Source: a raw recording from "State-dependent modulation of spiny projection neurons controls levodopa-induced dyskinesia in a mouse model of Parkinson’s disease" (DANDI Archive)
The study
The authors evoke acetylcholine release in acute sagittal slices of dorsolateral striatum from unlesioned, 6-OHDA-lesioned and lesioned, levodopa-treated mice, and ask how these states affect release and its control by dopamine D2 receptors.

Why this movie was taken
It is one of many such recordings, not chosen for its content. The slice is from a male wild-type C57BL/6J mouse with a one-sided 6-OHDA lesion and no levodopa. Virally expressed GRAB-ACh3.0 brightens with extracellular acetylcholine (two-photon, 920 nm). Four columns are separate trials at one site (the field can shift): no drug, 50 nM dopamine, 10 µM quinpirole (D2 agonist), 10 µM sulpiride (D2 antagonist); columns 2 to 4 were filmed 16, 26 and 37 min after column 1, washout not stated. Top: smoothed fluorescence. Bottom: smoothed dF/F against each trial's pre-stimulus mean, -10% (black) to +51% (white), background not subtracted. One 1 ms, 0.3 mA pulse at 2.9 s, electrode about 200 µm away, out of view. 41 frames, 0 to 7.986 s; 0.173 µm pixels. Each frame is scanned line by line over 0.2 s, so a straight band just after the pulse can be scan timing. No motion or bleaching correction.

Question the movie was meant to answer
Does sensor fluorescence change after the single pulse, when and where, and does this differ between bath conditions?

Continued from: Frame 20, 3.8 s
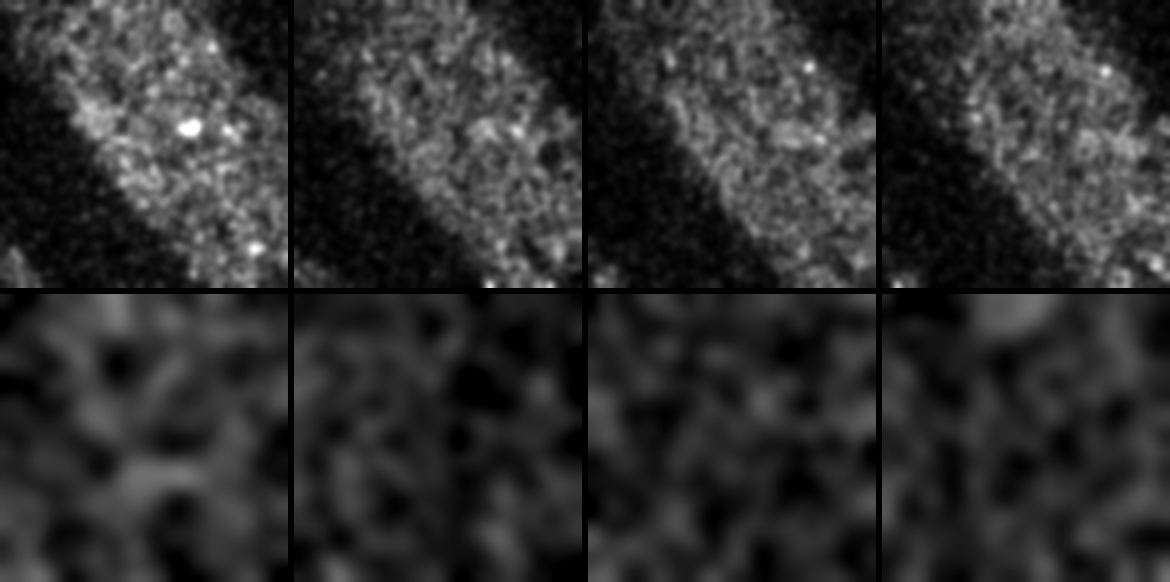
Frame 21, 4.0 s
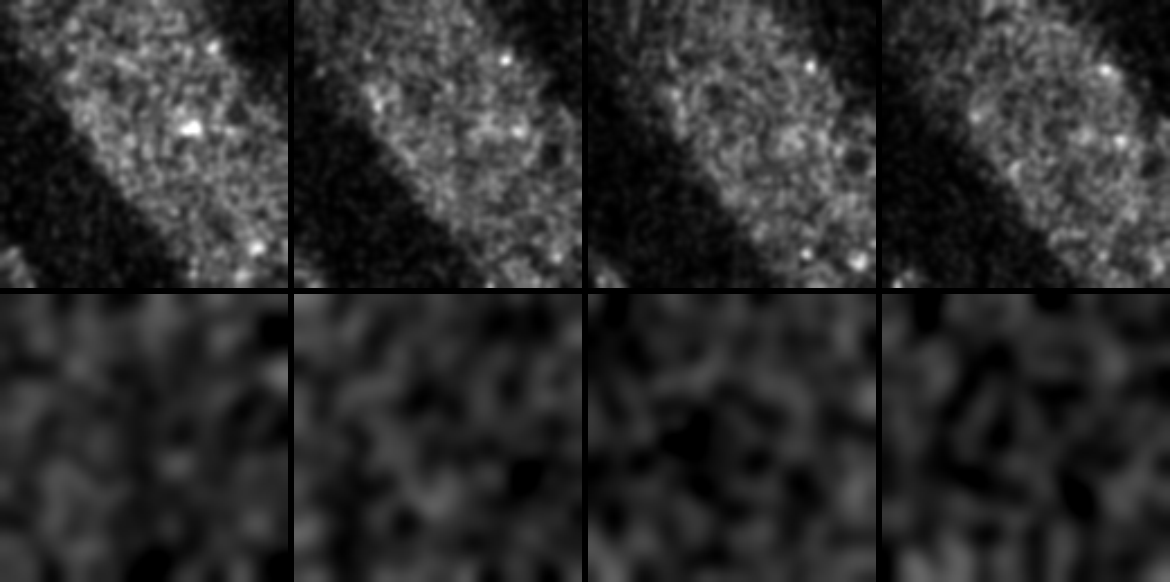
The evoked acetylcholine response is now lost in baseline mottling, about 1.1 s after the pulse. Without drug, the patch at the lower edge of the neuropil has gone by 4.0 s. The weak elevations that remain are no stronger inside the neuropil than over the sensor-poor zone beside it, where GRAB-ACh3.0 could report little. Cholinesterase has therefore probably cleared the released transmitter and most of the sensor has unbound it, although a small residue could still hide in the noise.

Under sulpiride, the raised patch at the top of the neuropil has also vanished, so it was not the start of a second wave of release. New patches there lie mostly over the sensor-poor zone at the bottom, which favours noise. A punctum brightens near the lower neuropil edge under quinpirole, but with no spreading dF/F rise around it, slight refocusing explains it better than escape from D2 suppression.

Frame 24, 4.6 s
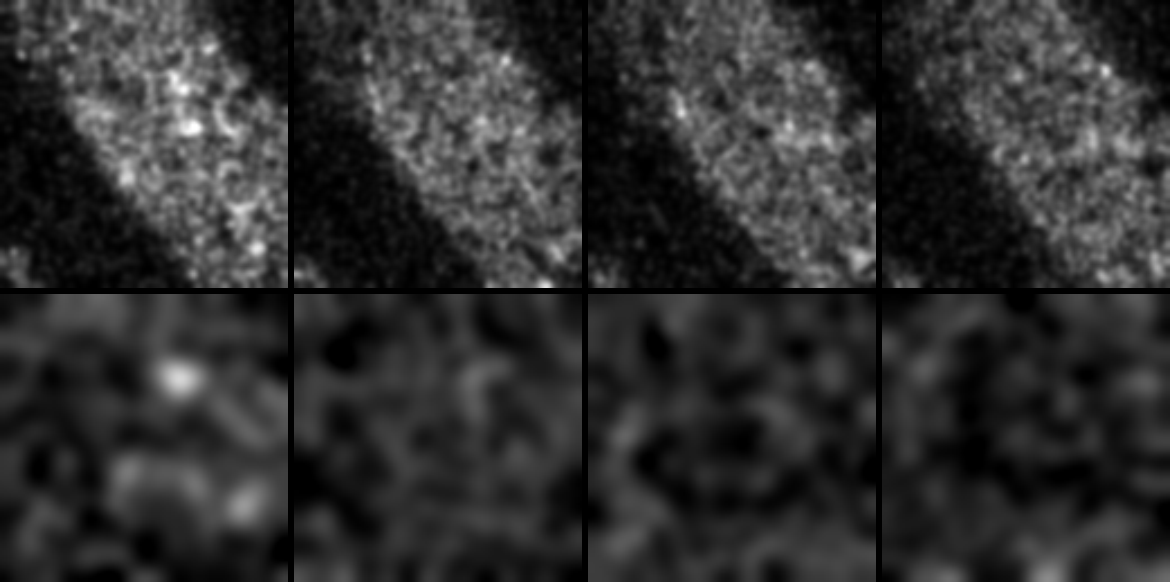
Without drug, acetylcholine is probably being released again, this time spontaneously and in patches. The neuropil stays at baseline mottling through 4.4 s. At 4.6 s, about 1.7 s after the pulse, GRAB-ACh3.0 then brightens strongly at a spot just above the brightest punctum, and more weakly at several places in the lower neuropil.

Unlike the earlier mottling, these rises are large, lie mostly where sensor is plentiful, and match new bright texture in the fluorescence itself. The brightest punctum keeps its place, which argues against a large tissue shift, although local refocusing remains possible. Several sites rising within one frame could mean that one pacemaking interneuron fired and its branching axon released at scattered varicosities. A delayed rebound after the pulse is also possible, but one event cannot separate the two.

Dopamine, quinpirole and sulpiride show nothing comparable. D2 suppression could explain the first two but not sulpiride, so chance timing may be enough.

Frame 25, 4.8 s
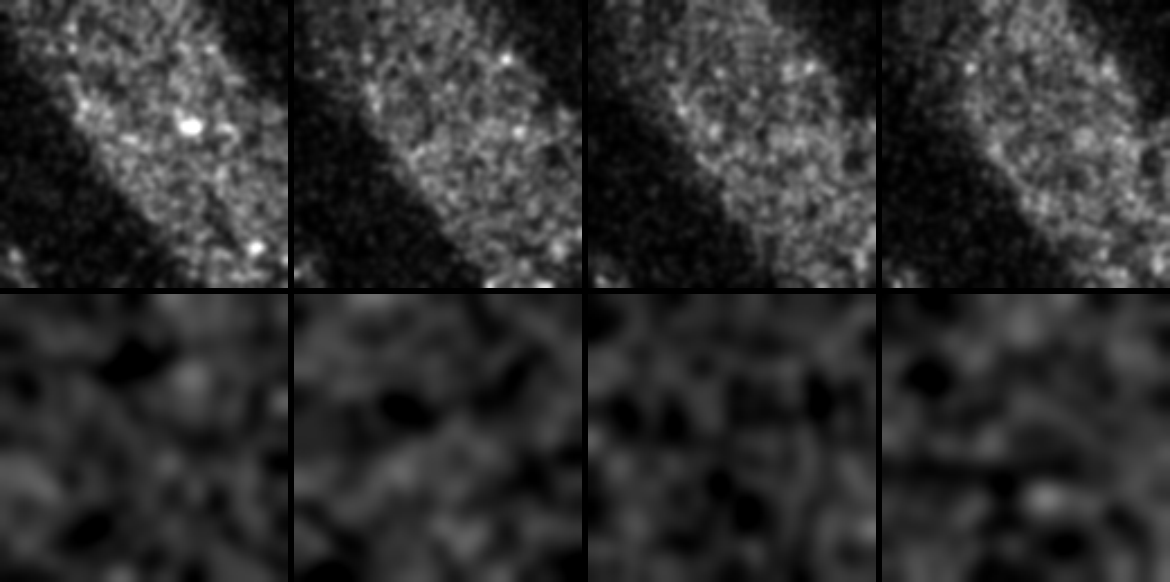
Without drug, the acetylcholine system is back near rest at 4.8 s, so most of the candidate release at 4.6 s lasted only one frame. The patches in the lower neuropil are gone, and the strongest spot, just above the brightest punctum, keeps only about a quarter of its height. Diffusion, destruction by cholinesterase and sensor unbinding could explain this, since the evoked response fell to about a third of its height within one frame. At 4.6 s the spot was about twice as tall as any mottling in the interior of the neuropil before the pulse, and the rest of the neuropil rose slightly with it, so photon noise is an unlikely cause. Brief refocusing could still mimic a local event, so spontaneous release is probable but not established.

The brightest punctum and a smaller one near the lower neuropil stay intense as the patches vanish, supporting aggregates or autofluorescence.

Dopamine and quinpirole show no distinct release. Under sulpiride, a small raised patch appears near the lower neuropil's edge, too weak and too brief so far to indicate interneurons freed from D2 control.

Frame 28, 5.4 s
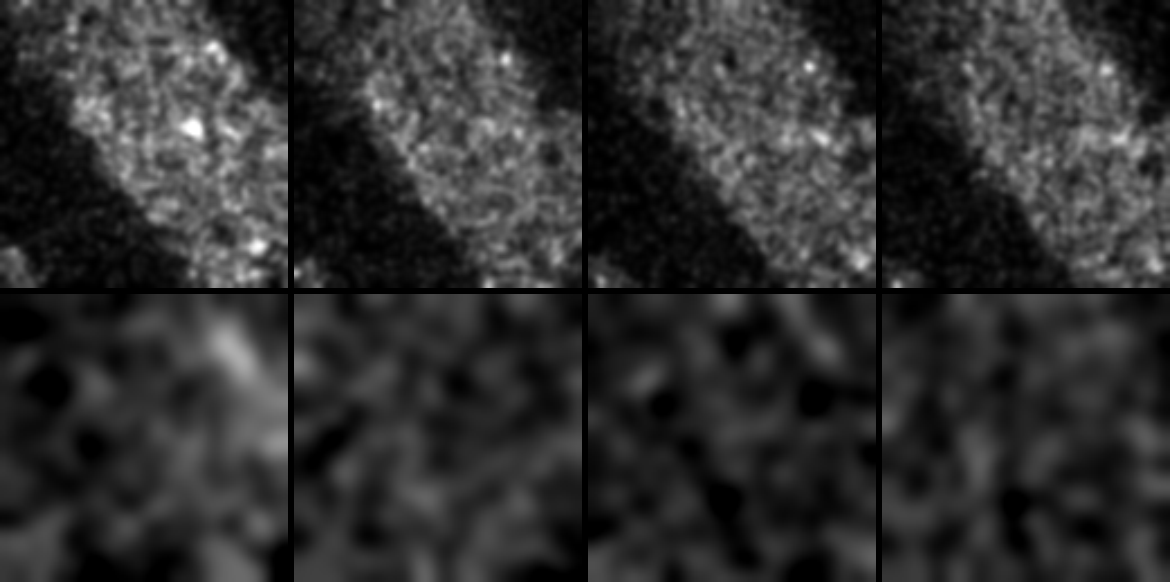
Without drug, acetylcholine is probably released locally again at 5.4 s. The neuropil is near baseline at 5.2 s. GRAB-ACh3.0 then brightens along one edge, in a band that starts at an already visible punctum and runs beside the sensor-poor zone. A cholinergic axon firing spontaneously could release along such a path. Dips appear near the opposite edge and the tissue has crept sideways by about 0.1 µm, toward the brightened side. So small a shift should raise the edge signal by less than 10%, however, whereas the band rises by about 40% at its strongest point, and the rest of the neuropil rises slightly too. Movement may therefore add to the change without explaining it, although local refocusing remains possible. The rise is far less extensive than the evoked one.

The faint remnant of the 4.6 s candidate stays in place through 5.0 s and is lost by 5.2 s. That favours real release with sensor unbinding over noise, without establishing it.

Under sulpiride, the 4.8 s patch is gone by 5.0 s, so D2 block still shows no sustained spontaneous release. Dopamine stays quiet, and quinpirole has only a weak streak near the same edge, with a dip beside it, which also suggests noise or movement.

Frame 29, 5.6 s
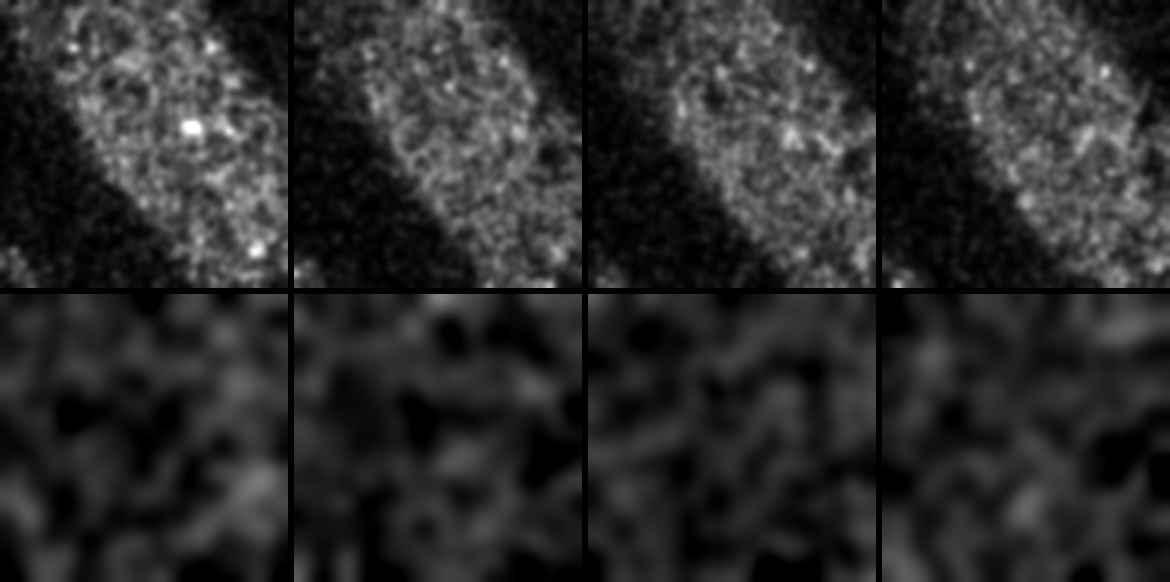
Without drug, the acetylcholine system is back near rest at 5.6 s, and the candidate release along the neuropil's edge has lost most of its height within one frame. GRAB-ACh3.0 falls along the whole band, and the punctum where it began dims too. Fast clearance of acetylcholine could explain this, as the evoked response also lost most of its height within one frame. Brief refocusing would produce the same loss. The slight sideways creep of the tissue has not reversed, so the band's disappearance cannot be put down to the neuropil sliding back; the choice between release and refocusing stays open.

A weaker patch remains or arises in the lower neuropil, but a similar one lies over the sensor-poor zone, so noise is sufficient to explain it.

Dopamine and quinpirole still show no distinct release; a punctum dims in each without a matching fall across the neuropil. Under sulpiride, a faint patch near the lower edge is no stronger than earlier flicker, so D2 block still reveals no sustained spontaneous release.

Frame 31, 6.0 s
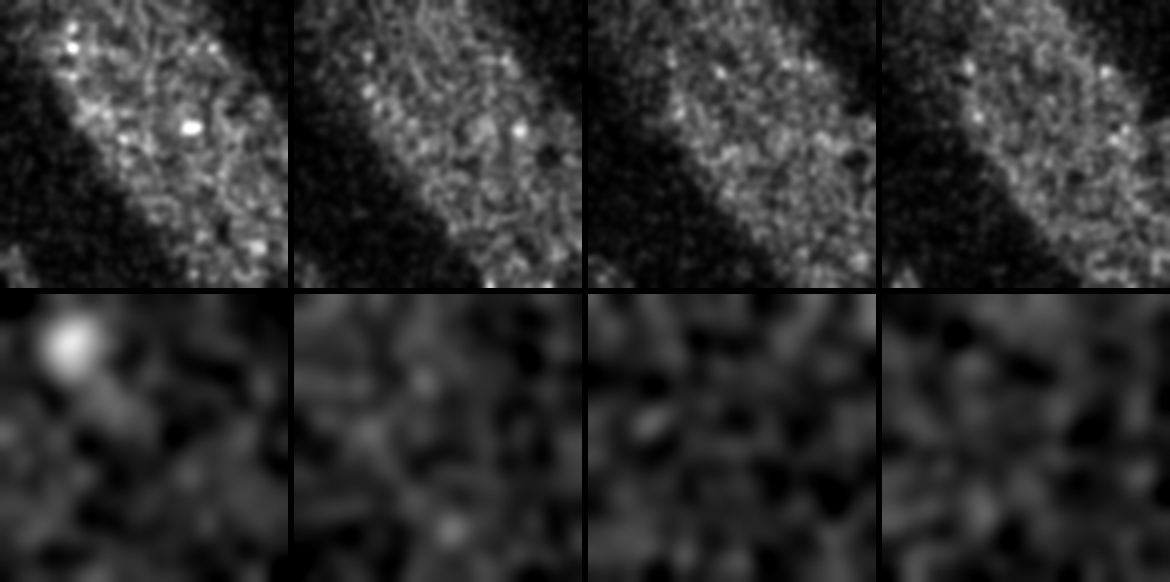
Without drug, acetylcholine is probably released locally at 6.0 s, in the strongest such candidate since the pulse. The upper neuropil edge is at baseline through 5.8 s. GRAB-ACh3.0 then brightens in one compact spot close to the display limit, with a weaker tail along the edge, while most of the strip stays flat. A few varicosities on one spontaneously firing cholinergic axon could do this, with cholinesterase limiting the spread; the pulse, by contrast, recruited most of the neuropil.

Several puncta and the texture between them brighten together, and the brightest punctum holds its place without a matching dip opposite, so a sideways shift is unlikely. Local refocusing of edge puncta remains possible, since smoothing would blur them into a round spot. The next frames should show whether it decays.

Under dopamine, a thin line along the neuropil edge at 5.8 s is gone by 6.0 s, favouring slight movement. Quinpirole and sulpiride show only weak flicker, so blocking D2 receptors still unmasks no comparable release.

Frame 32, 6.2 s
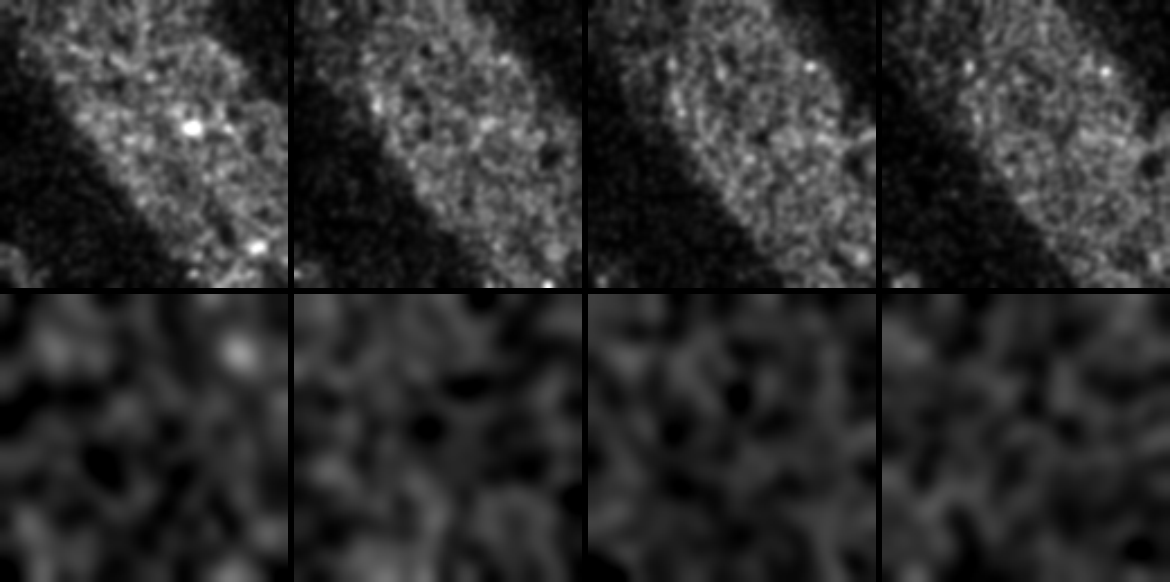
Without drug, the local acetylcholine signal at the upper neuropil edge has largely gone by 6.2 s. GRAB-ACh3.0 loses about four-fifths of its rise there, and the bright puncta fade with it. Clearance of acetylcholine and sensor unbinding could do this, since the evoked response fell almost as fast, but puncta leaving focus would look the same. The small remainder sits partly toward the sensor-poor zone, so it is only weak evidence of a decaying tail. The 6.0 s spot stood far above the mottling and could not be produced by the tissue's slight sideways creep, so spontaneous release remains the likelier reading, but one bright frame does not establish it.

A weaker spot now appears at the opposite edge, within about 1 µm of where the 5.4 s band began. It is again several times larger than the creep should produce, so the same few varicosities may have released twice, or one edge structure may be moving in and out of focus. Dips along and beyond the first edge fit slight movement or noise.

Dopamine, quinpirole and sulpiride show only weak mottling, so D2 block still unmasks no sustained release.

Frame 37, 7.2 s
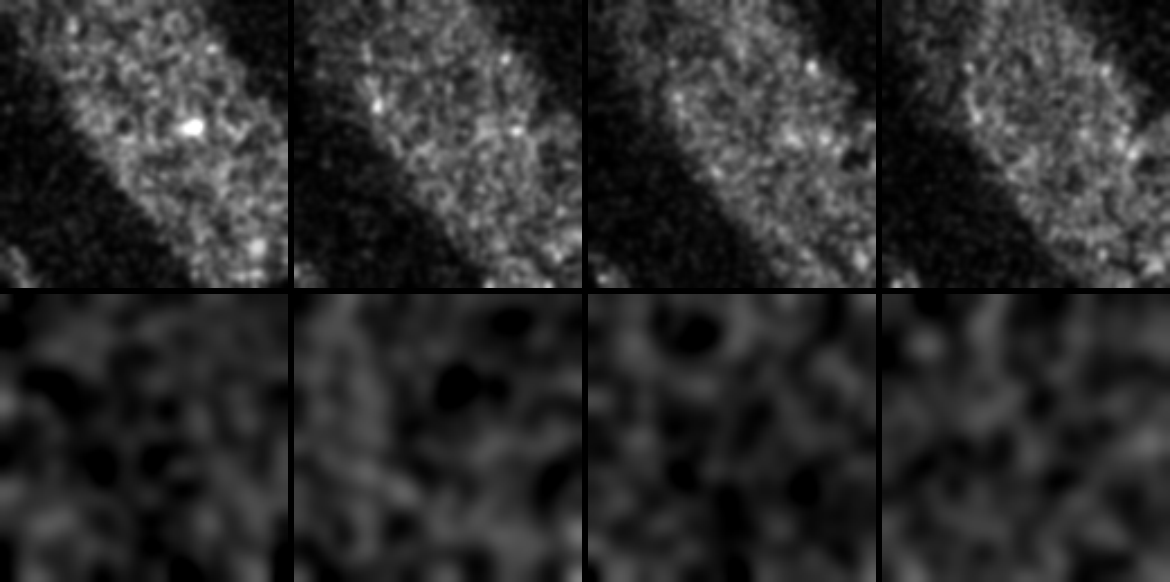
The acetylcholine system stays near rest in all four conditions from 6.4 to 7.2 s, more than four seconds after the pulse, with no new release that stands clear of the mottling. Without drug, the spot at the opposite neuropil edge fades to a weak streak at 6.4 s. A similar streak appears there at 6.8 s and is gone by 7.0 s. This flicker along a sensor boundary fits slight movement better than repeated cholinergic release.

Under sulpiride, GRAB-ACh3.0 rises modestly in one lower neuropil patch at 7.0 s and is back in the mottling by 7.2 s. A brief spontaneous release is possible, but a single weak frame gives no evidence that D2 block has freed the interneurons.

Under quinpirole, a dip follows the neuropil edge at 7.0 s and then disappears, again suggesting movement. Dopamine's faint raised band at 7.2 s also lies near an edge and is too weak to indicate escape from D2 suppression.

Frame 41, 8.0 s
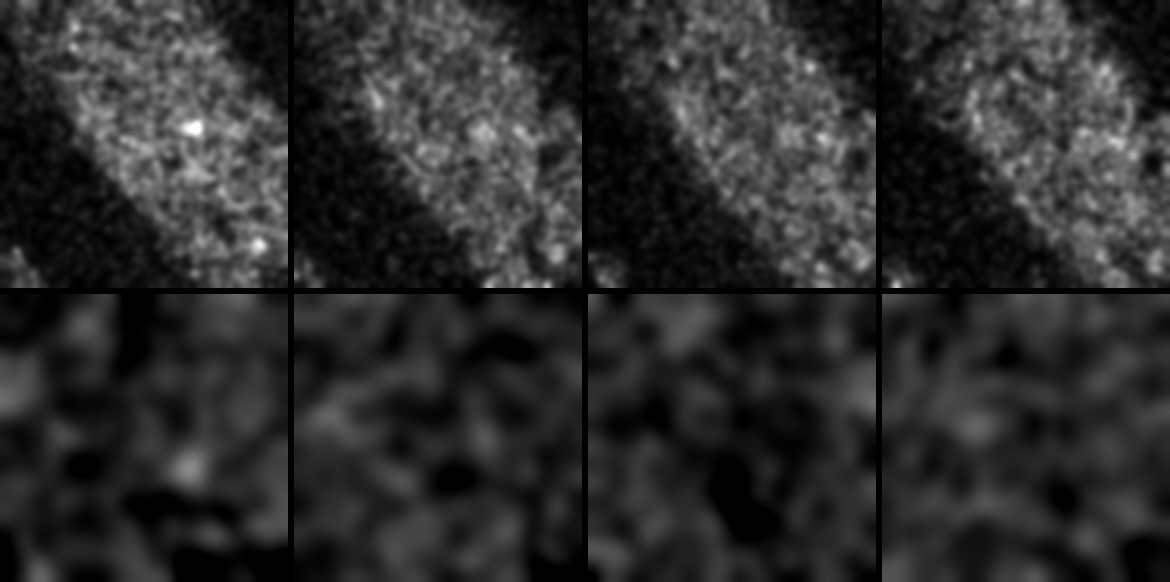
The acetylcholine system ends the recording near rest in all four conditions, with no broad release after the single evoked burst. Without drug, GRAB-ACh3.0 rises in a small spot just below the brightest punctum at 8.0 s. With dips beside it and no later frame to show decay, local release cannot be told from noise.

Under sulpiride, a bright patch at 7.6 s lies over a sensor-bearing fragment across the dark zone and is gone by 7.8 s, so slight refocusing explains it as well as release. Dopamine's weak patch at 7.6 to 7.8 s straddles the neuropil edge and fades, and quinpirole's dip at 8.0 s also lies near an edge; neither indicates a change in D2 control.

Overall, the pulse evoked brief, widespread release without drug, about a quarter of that response with dopamine, none recognisable with quinpirole, and about two-thirds under sulpiride. D2 receptors therefore probably still restrain release in this tissue, but one trial per bath, in fixed order, cannot exclude rundown or drug carry-over.

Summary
Cholinergic interneurons supply striatal neuropil through dense axons. Diffusion and cholinesterase quickly remove the acetylcholine they release, and D2 receptors can restrain that release through Gi-coupled signalling. From 0 to 2.8 s, no sustained or spreading release stood out in any bath, although normalisation to each trial's own baseline hides differences in tonic acetylcholine. By 3.0 s, the pulse had raised GRAB-ACh3.0 by about 37% across the neuropil without drug, probably because many axons fired together. Under sulpiride the rise was broad but smaller, about 24%. Dopamine left about 10% and quinpirole none, consistent with D2 receptors suppressing release. By 3.2 s the no-drug signal had fallen to about 13% and the sulpiride signal to about 5%. A weak no-drug tail faded into mottling by about 4.0 s, probably as the transmitter was cleared and the sensor unbound it. Later no-drug events at 4.6, 5.4 and 6.0 s were brief and local, but clearly larger than the mottling. They are probably spontaneous release, with local refocusing the main alternative. No second broad wave followed.

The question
The movie answers this largely. GRAB-ACh3.0 clearly brightens after the pulse without drug: the rise is present at 3.0 s, about a third as large at 3.2 s, weak at 3.4 to 3.8 s and lost by 4.0 s. Sulpiride gives about two-thirds of that rise, dopamine about a quarter, and quinpirole no recognisable response, then or later. Where release begins is unresolved: the strongest signal lies where the scan first met the response, and the gradient across the strip fits decay during the 0.2 s scan. The difference between baths is visible and fits D2 suppression, but the cause is not proven. There is one trial per bath in fixed order, so rundown, drug carry-over and field shifts remain possible. Recovery under sulpiride argues against irreversible rundown alone. Three single-pulse recordings from other mice in the dataset, one lesioned and two levodopa-treated, show the same reduction: 25-30% without drug, 5-9% with dopamine and 1-2% with quinpirole. Their sulpiride responses vary more, from 11 to 34%, and they share the same drug order.

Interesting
First, the evoked signal decays with a time constant of about 0.2 s, similar without drug and under sulpiride, and 0.11-0.18 s in three other recordings. The display limit clips the peak and so hides some of the fall rather than exaggerating it. I am confident in the fall and less sure what sets it. Cholinesterase inhibition prolongs such signals in other slices [PMC13449880], while modelling suggests that diffusion ends the fastest, most local part [PMC8878708]. Faster line scans with and without a cholinesterase inhibitor would separate clearance from sensor unbinding.

Second, just 50 nM dopamine cut the response to about a quarter, and quinpirole abolished it. If this is the lesioned side, D2 control survives dopamine loss and may even be supersensitive. Confidence is moderate for the reduction, which recurs in other recordings, and low for supersensitivity. Dose-response curves in lesioned and unlesioned slices, in randomised order with time-matched vehicle, would test it.

Third, the strong late local events (4.6, 5.4 and 6.0 s) appear only without drug. The 4.6 and 6.0 s spots, about 3 to 5 µm across, fade about as fast as the evoked signal, and one edge site brightens at both 5.4 and 6.2 s. Tissue creep of about 0.1 µm is too small to explain them. Single interneurons may release through small groups of varicosities, with moderate confidence, because refocusing is not excluded. Longer recordings with tetrodotoxin, a muscarinic antagonist that blocks the sensor and a second, reference fluorophore could separate release from refocusing.

